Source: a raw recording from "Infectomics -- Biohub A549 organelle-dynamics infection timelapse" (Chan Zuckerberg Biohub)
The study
An archive of live A549 human lung adenocarcinoma cells carrying fluorescent organelle reporters, imaged in 3D over time on Mantis, a label-free and light-sheet fluorescence microscope, with or without virus.

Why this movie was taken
It is one of six fields of well A2 (Zika virus, MOI 5) with this marker; six uninfected fields come from well A1. Fields of one well can overlap, so they are not independent replicates. Nobody chose this recording for what it shows. Top panel: light-sheet fluorescence, green = SEC61B (endoplasmic reticulum), magenta = mCherry viral infection sensor. From general knowledge, not the record, such sensors are anchored in the endoplasmic reticulum and move into the nucleus once the viral protease cuts them. Bottom panel: label-free phase of the same field, one plane. 66 frames, 30 min apart, 3.5 to 36 h after infection (taking the archive's 'hours post perturbation' as the first frame); 0.186 µm per pixel. Fluorescence is a projection that may not span the whole cell depth, reduced in size, with gamma 0.7 and fixed contrast; the brightest parts can saturate. Bleaching, drift and focus are uncorrected. There is no nuclear or membrane stain shown.

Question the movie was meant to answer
Do the endoplasmic reticulum marker, the sensor signal and the cells' form change over this period after Zika virus is added, and if so when and in which cells?

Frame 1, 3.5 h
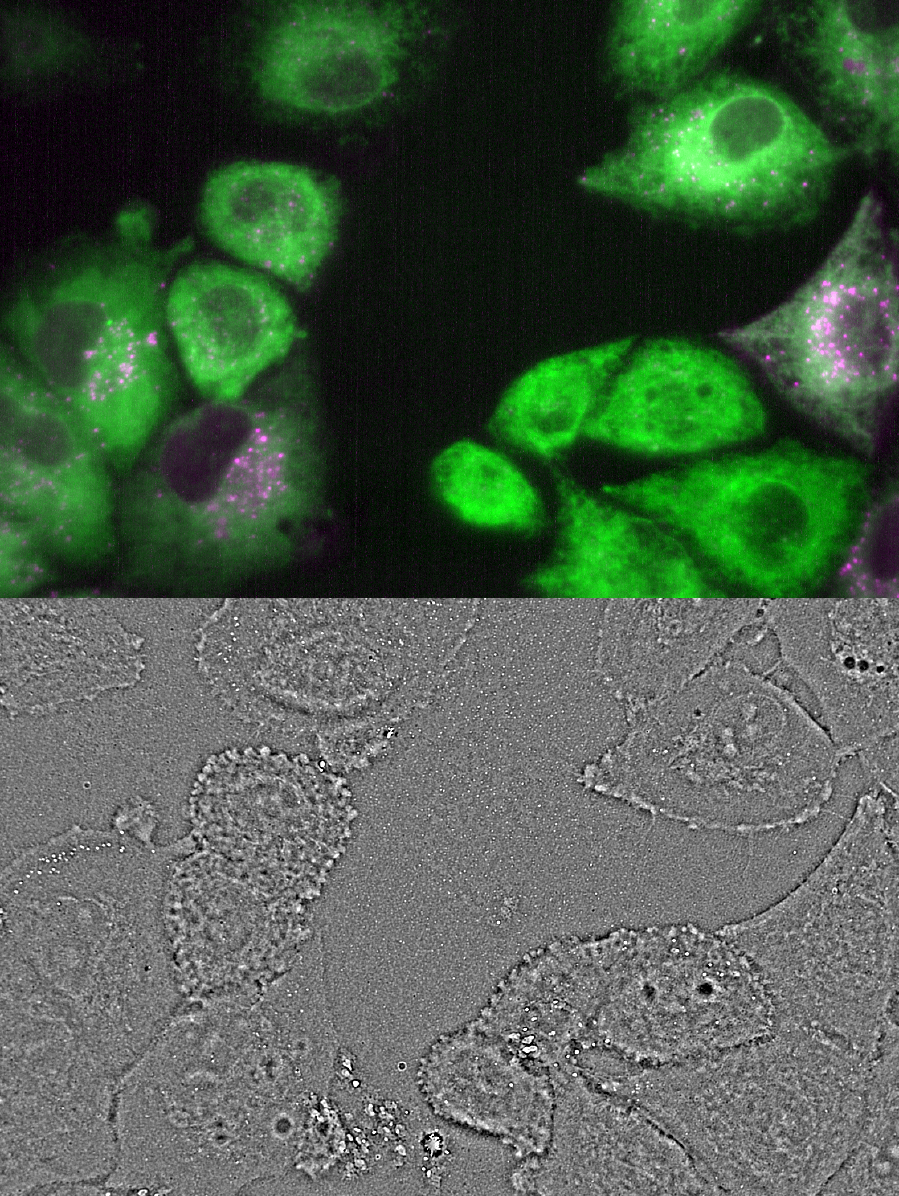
These A549 lung epithelial cells carry SEC61B, part of the channel that threads new proteins into the endoplasmic reticulum (ER). Zika depends on that membrane: in other work, its polyprotein is made and inserted there, its NS2B-NS3 protease cuts it, and viral RNA is copied in ER pockets that gather beside the nucleus. The sensor, if built as usual, sits on the ER until that protease frees its mCherry to enter the nucleus.

At 3.5 h the ER looks largely intact. SEC61B spreads through the cytoplasm as a fine mesh, densest near the nucleus, and in the upper right cell it outlines the nuclear envelope. No nucleus has clearly filled with mCherry, so there is no sign yet of protease activity, as expected this early. Sensor level varies widely: one cell at the right edge carries it diffusely and in puncta, several show mainly puncta beside the nucleus, probably in lysosomes or Golgi, and the brightest SEC61B cells show almost none, so they may be unable to report infection.

Form varies too. Broad, flat cells adjoin compact, thicker ones with knobbly margins, and one compact cell holds two ER-free bodies, perhaps vacuoles or lipid droplets. Such differences are the starting point, and cannot yet be attributed to virus.

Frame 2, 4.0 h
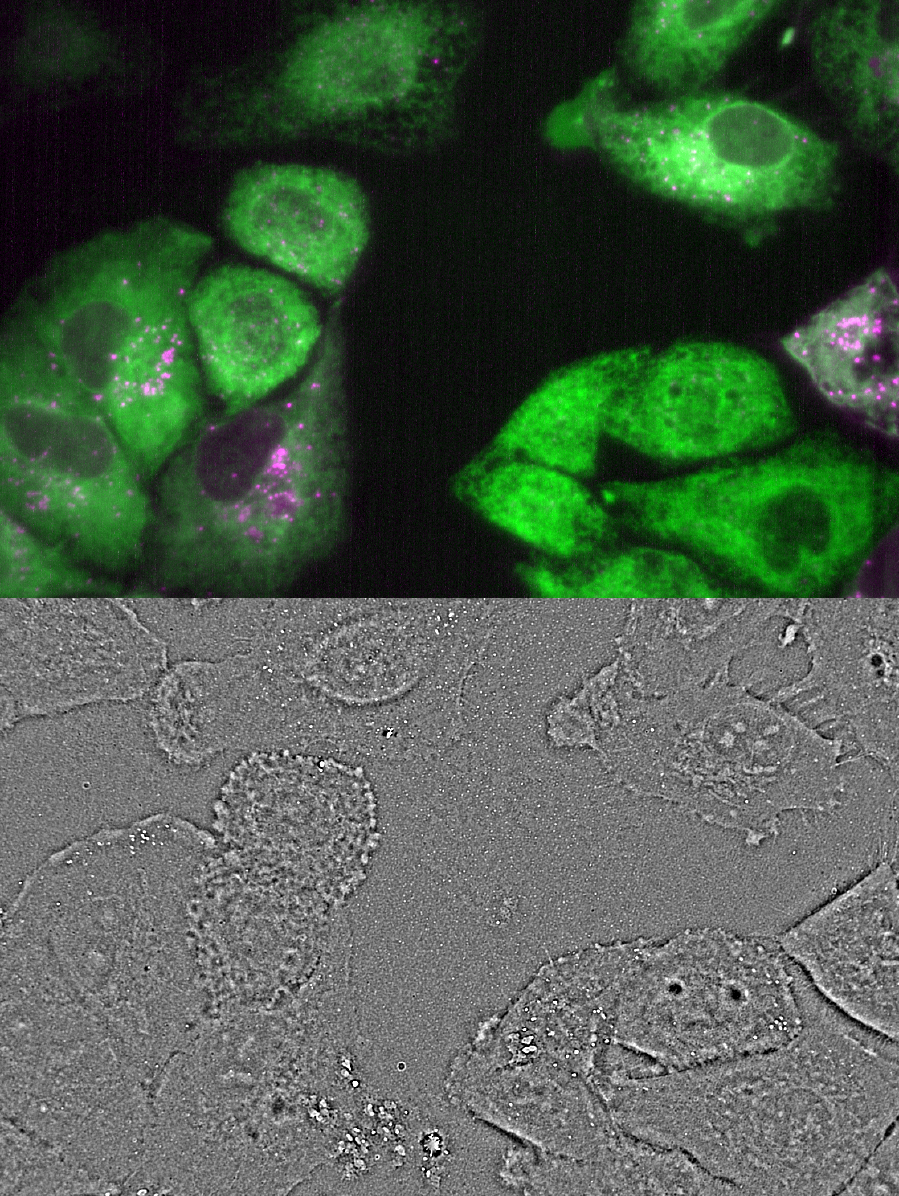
The cells are crawling and reshaping, and their ER is remodelling with them. Debris stays put while the compact pair and the cell with two ER-free bodies shift, so this is movement of cells, not stage drift.

The small compact cell beside that one spreads out: its thick, knobbly margin flattens and SEC61B opens into a looser mesh toward the edge, probably as ER tubules extend along microtubules into new cytoplasm. The sensor-rich cell at the right edge does the reverse, pulling back its pointed corners. The bright upper right cell loses its pointed end, and a blunt, ruffled lobe containing SEC61B now extends there.

No nucleus has filled with mCherry, and sensor puncta still cluster beside nuclei, so there is no evidence yet of protease cleavage. Spreading and retraction occur together in neighbours, which fits ordinary A549 motility better than a shared viral effect. The compact form is therefore, at least in one cell, reversible.

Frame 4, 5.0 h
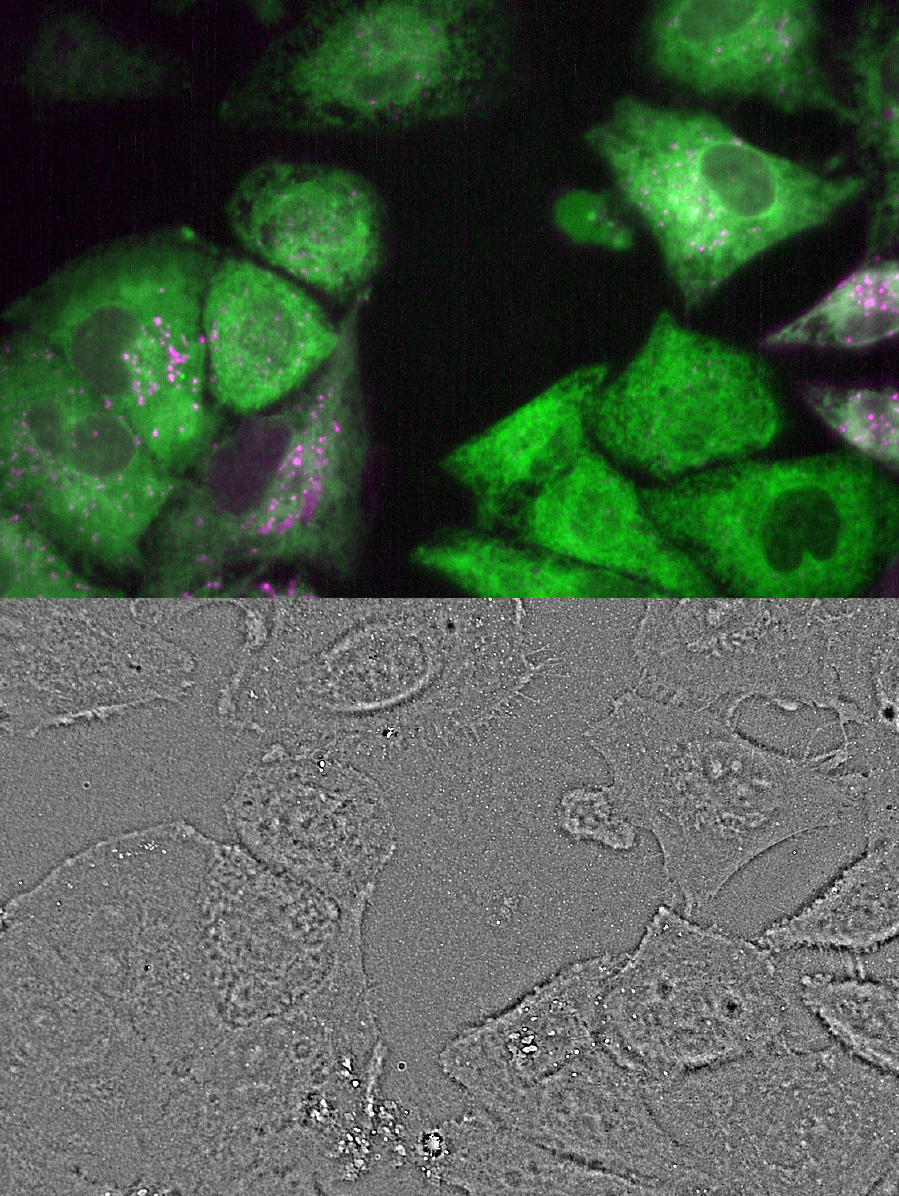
The cells keep crawling, and the strongest pulling is in the bright upper right cell. The blunt lobe swings to its opposite flank, joined at 4.5 h by a stalk of stretched ER. By 5.0 h it is a SEC61B-filled body with no visible ER bridge, while the cell spreads into pointed corners. I earlier called this a ruffle; it is more likely a cytoplasmic fragment being shed or dragged, though a thin tether could remain.

The sensor-rich territory at the right edge parts into two tapered pieces, each with puncta. These could be neighbours separating or arms joined out of view; no mitotic rounding was seen.

The upper cell of the compact pair loses its knobbly margin and its peripheral ER loosens, supporting reversible compaction. The cell with two ER-free bodies pushes out a corner, and those bodies become faint, perhaps leaving the focal plane.

Sensor puncta stay cytoplasmic. One low-SEC61B cell has a faintly sensor-tinted nucleus, but it was so at 4.0 h, so cleavage is still not evident.

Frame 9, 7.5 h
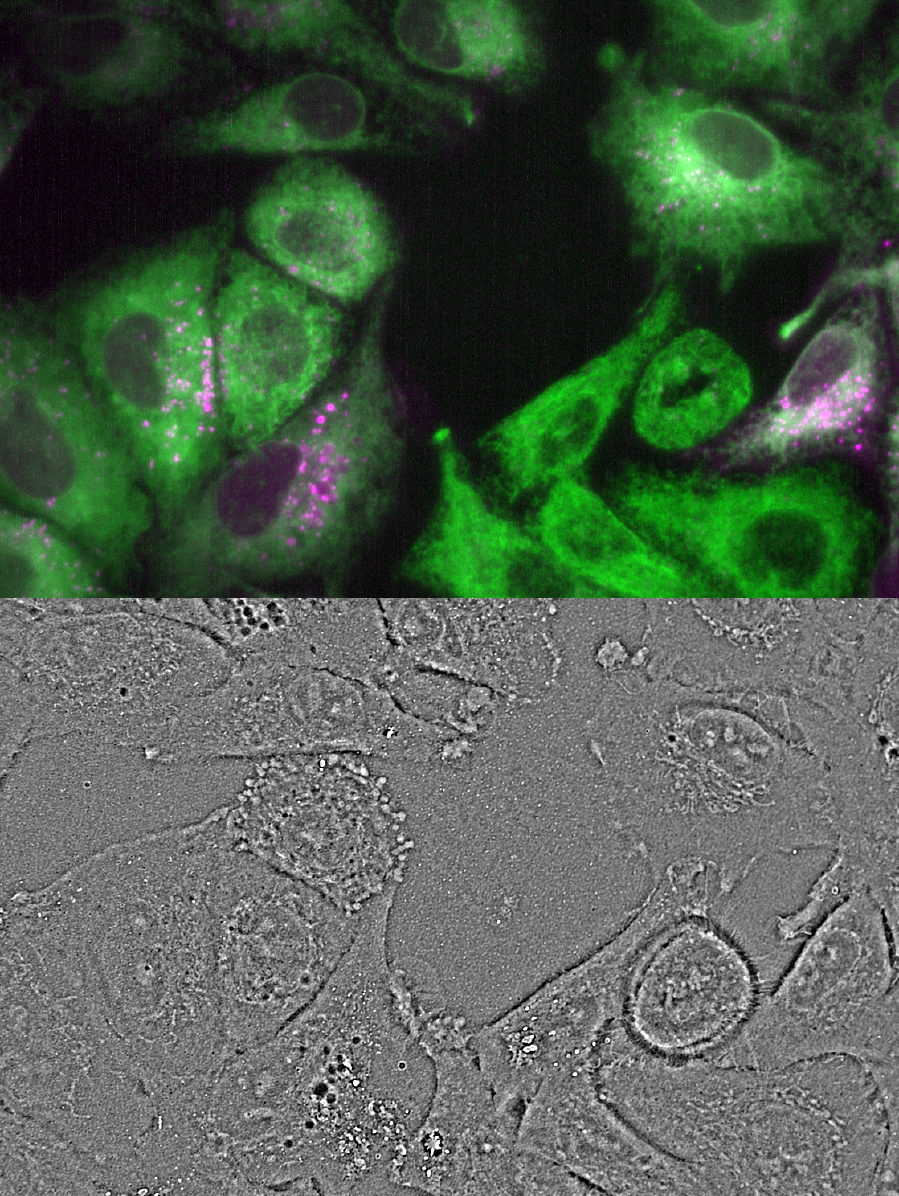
These cells are still cycling two to four hours after the first frame, so any early infection has not stopped division here. The flat upper cell rounds up at 5.5 h, held by radiating retraction fibres, with its ER cleared from the chromosome region. By 6.0 h two small daughters replace it, and they respread with SEC61B-rimmed nuclei.

The cell that held the ER-free bodies follows. It spreads until it touches the bright upper right cell, then between 7.0 and 7.5 h loses its nuclear outline and rounds up. Its ER surrounds a dark central bar, probably a metaphase plate, and a neighbour extends into the vacated space.

The bright upper right cell's SEC61B-filled body is gone by 5.5 h, when the cell's own margin reaches toward that spot, so it was probably a lobe drawn back in, not a shed fragment.

The two sensor-rich pieces were separate cells, since each shows a nucleus by 5.5–6.0 h. The one still in view has a faintly tinted nucleus but brighter perinuclear puncta, so cleavage remains unproven. The upper compact cell has regained its knobbly margin, so its earlier smoothing was temporary, while its lower partner flattens.

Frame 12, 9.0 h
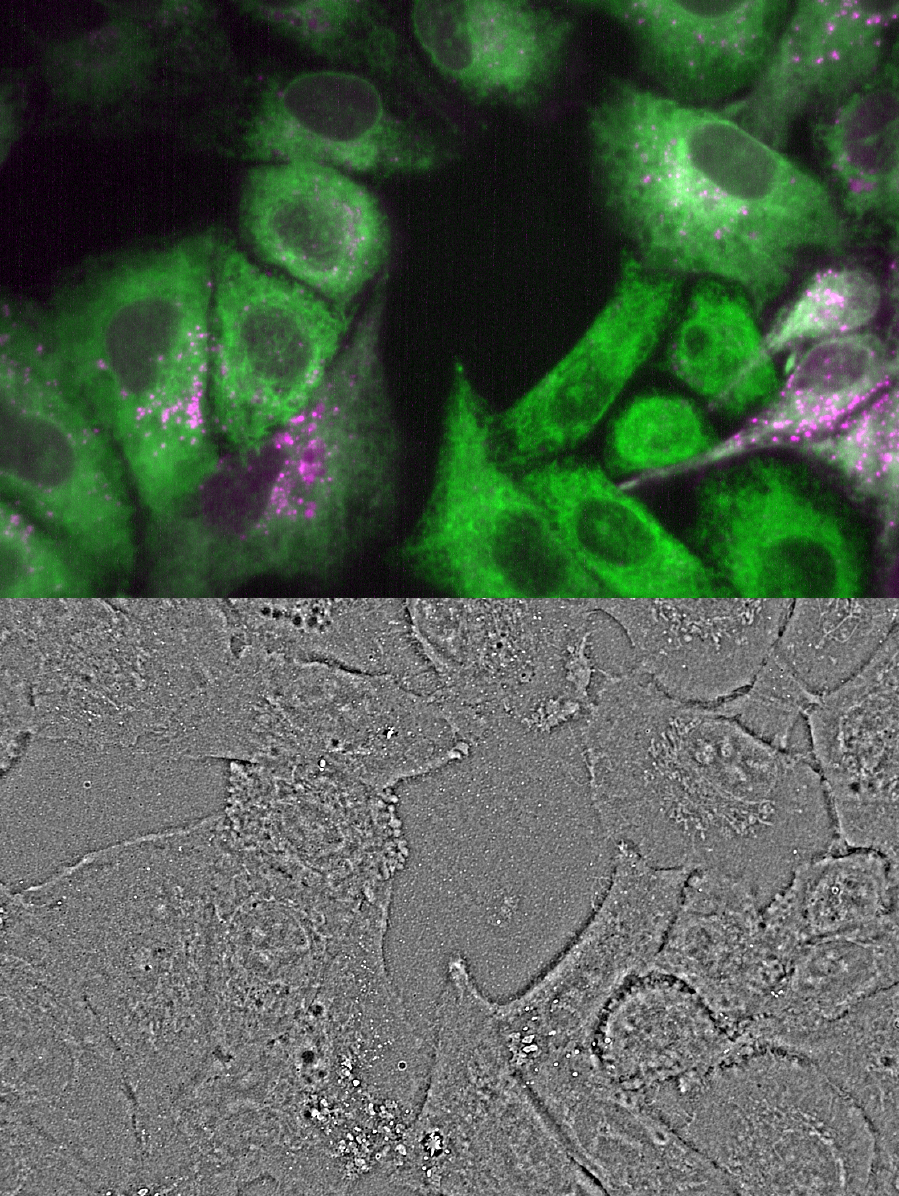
The dividing cell completes mitosis, confirming that the dark bar seen at 7.5 h was probably its metaphase chromosomes. By 8.0 h two round daughters replace it, each inheriting bright SEC61B but little sensor, so neither may be able to report infection. They recover unequally: by 8.5 h the upper daughter has flattened around an ER-rimmed nucleus, while at 9.0 h the lower one is still thick, with a knobbly margin. Its resemblance to the compact cells suggests that this form can arise after division or from crowding, without a viral cause.

Neighbours are closing the gap. The sensor-rich cell draws out a long ER-containing process past the lower daughter, another sensor-rich cell pulls its arm in and packs beside it, and the bright upper right cell broadens until it meets them.

In the low-SEC61B cell, puncta bunch beside the nucleus, probably as organelles move toward the centrosome. Its faint nuclear tint does not clearly grow, so protease activity is still not evident.

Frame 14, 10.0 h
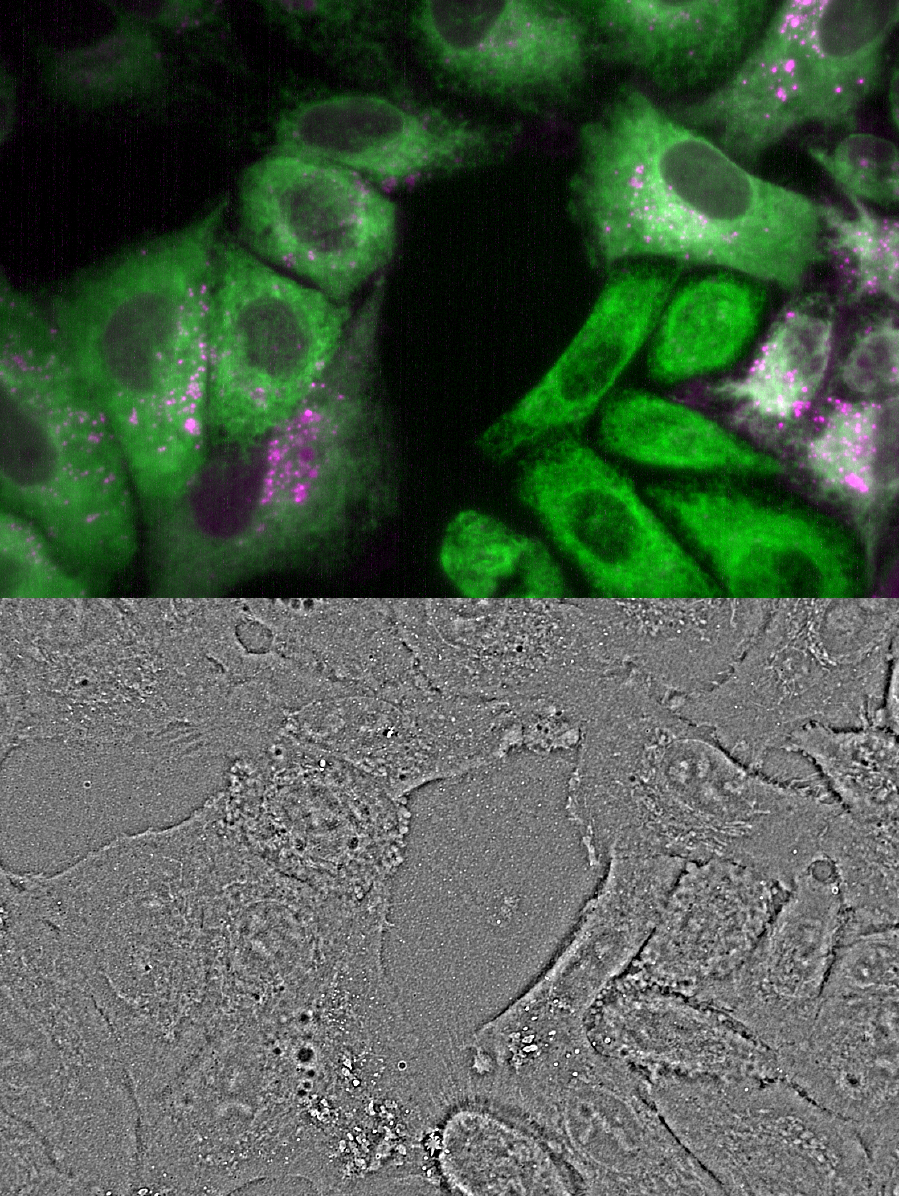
Neighbouring cells are now doing opposite things, some retracting while others spread. The SEC61B-rich cell at the lower edge of the gap keeps its pointed tip and oval nucleus at 9.5 h, then contracts within half an hour into a thick body with radiating fibres still marking its former footprint. Its ER looks folded and no nucleus is clear. Mitotic rounding is likely, but it is partly out of view and no chromosome plate is seen, so simple detachment remains possible.

The lower daughter elongates into a spindle as the sensor-rich cell withdraws its long process. The upper daughter spreads to a corner at 9.5 h, then compacts with a knobbly margin, so the recovery I described was temporary.

Across the gap, the upper cell pushes a thin lamella to the bright upper right cell, with its ER lagging behind the leading edge.

Sensor puncta remain cytoplasmic and the low-SEC61B nucleus stays only faintly tinted, giving no clear evidence of protease activity.

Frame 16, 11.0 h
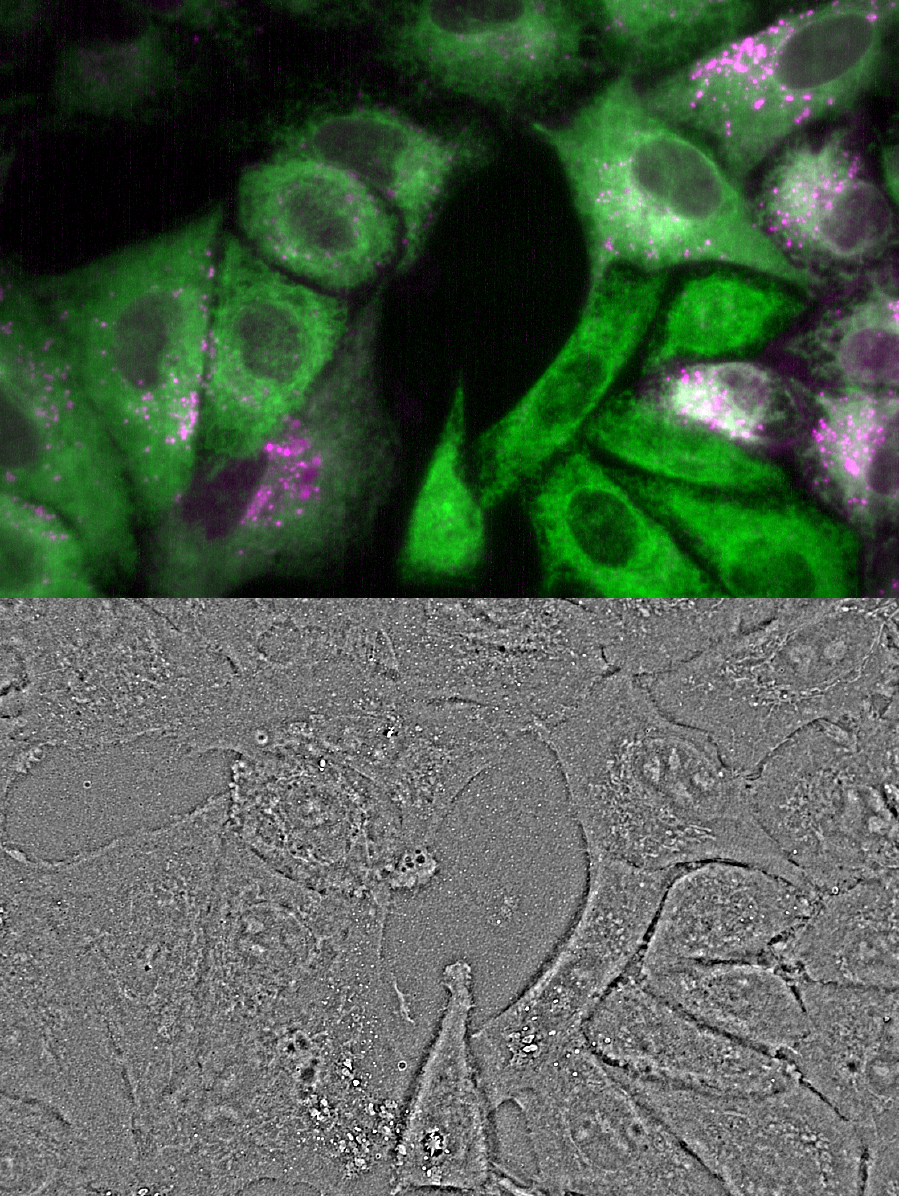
The contracted cell at the lower edge of the gap respreads within an hour, but whether it divided stays open. At 10.5 h only one rounded SEC61B-filled body is clearly there, covering roughly 190 µm², no smaller than the contracted cell half an hour earlier. The signal beside it at the field edge lies where a neighbour already was, so a second daughter is not established, though one could be out of view. By 11.0 h the body is a teardrop reaching into the gap with a knob-tipped process, so it regained adhesion and polarity within half an hour, which argues against simple detachment.

A sensor-rich cell wedges between the two earlier daughters, arm first at 10.5 h, then its nucleus and dense perinuclear ER follow by 11.0 h. The upper daughter stretches to a corner and its margin smooths again, so its form keeps switching. The gap becomes a smoother oval, perhaps because its border cells pull on a shared, tense edge.

Several sensor-rich nuclei at the right edge look faintly tinted, but stay dimmer than the cytoplasmic puncta. That could be out-of-focus signal, so protease activity remains unproven.

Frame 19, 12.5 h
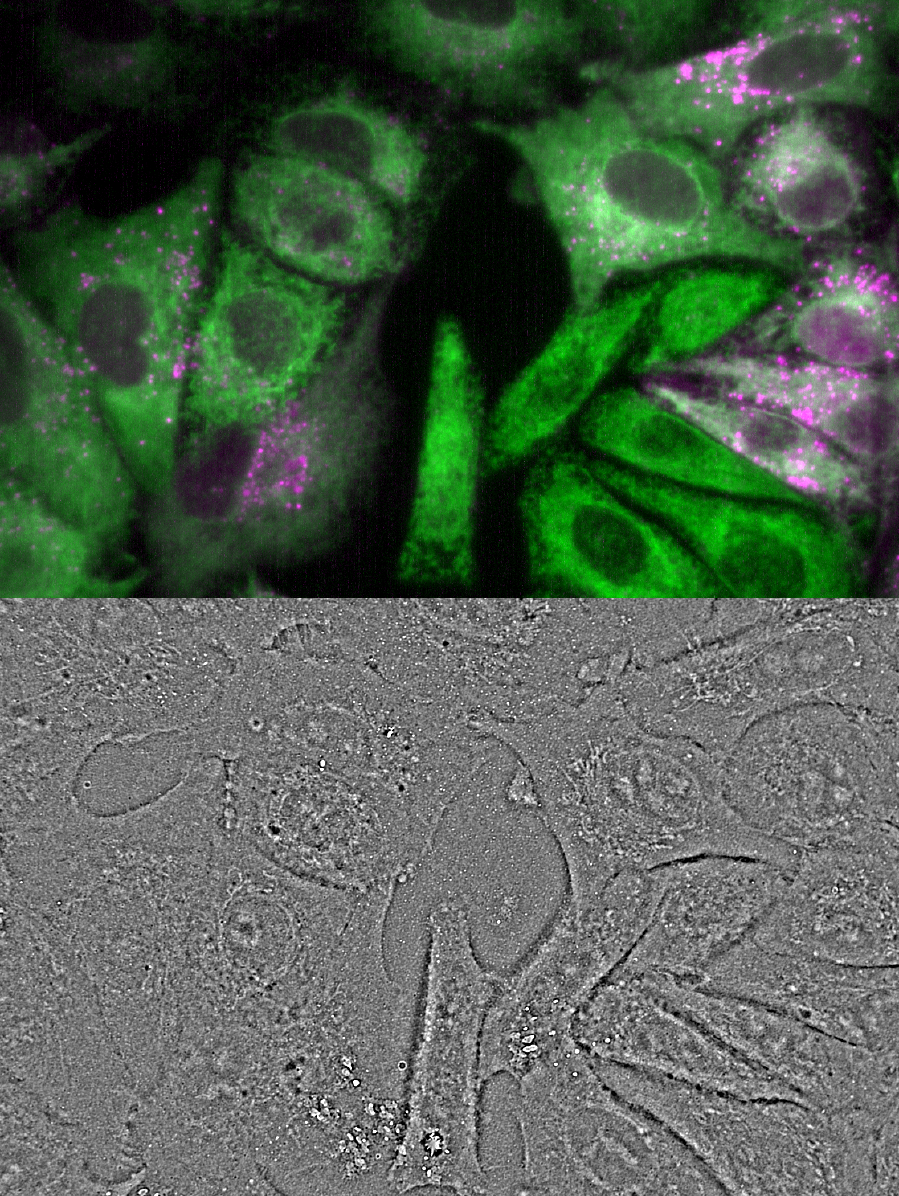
The cells are closing the open spaces by crawling and spreading. The respread cell at the lower edge drives itself up the central gap between 11.0 and 12.0 h, its teardrop lengthening into a column filled with SEC61B nearly to the tip. The advance then stalls, and by 12.5 h the knobbed end has become blunt and broad. The smaller gap beside the compact pair shrinks steadily, mostly as thin, ER-poor lamellae advance over it. The upper right cell's nucleus and body shift toward the central gap.

The sensor-rich cell wedged between the earlier daughters flattens from a compact body into a long taper by 12.0 h. Its dense perinuclear ER and puncta spread along it beside a sensor-rich neighbour, so that ER crowding probably reflected cell shape, and is not evidence of viral remodelling.

One right-edge nucleus now shows the clearest diffuse mCherry so far, about half as much again as an hour earlier. Early protease cleavage is possible, but it was already tinted at 11.0 h and is only now fully in view, so it needs to persist or brighten.

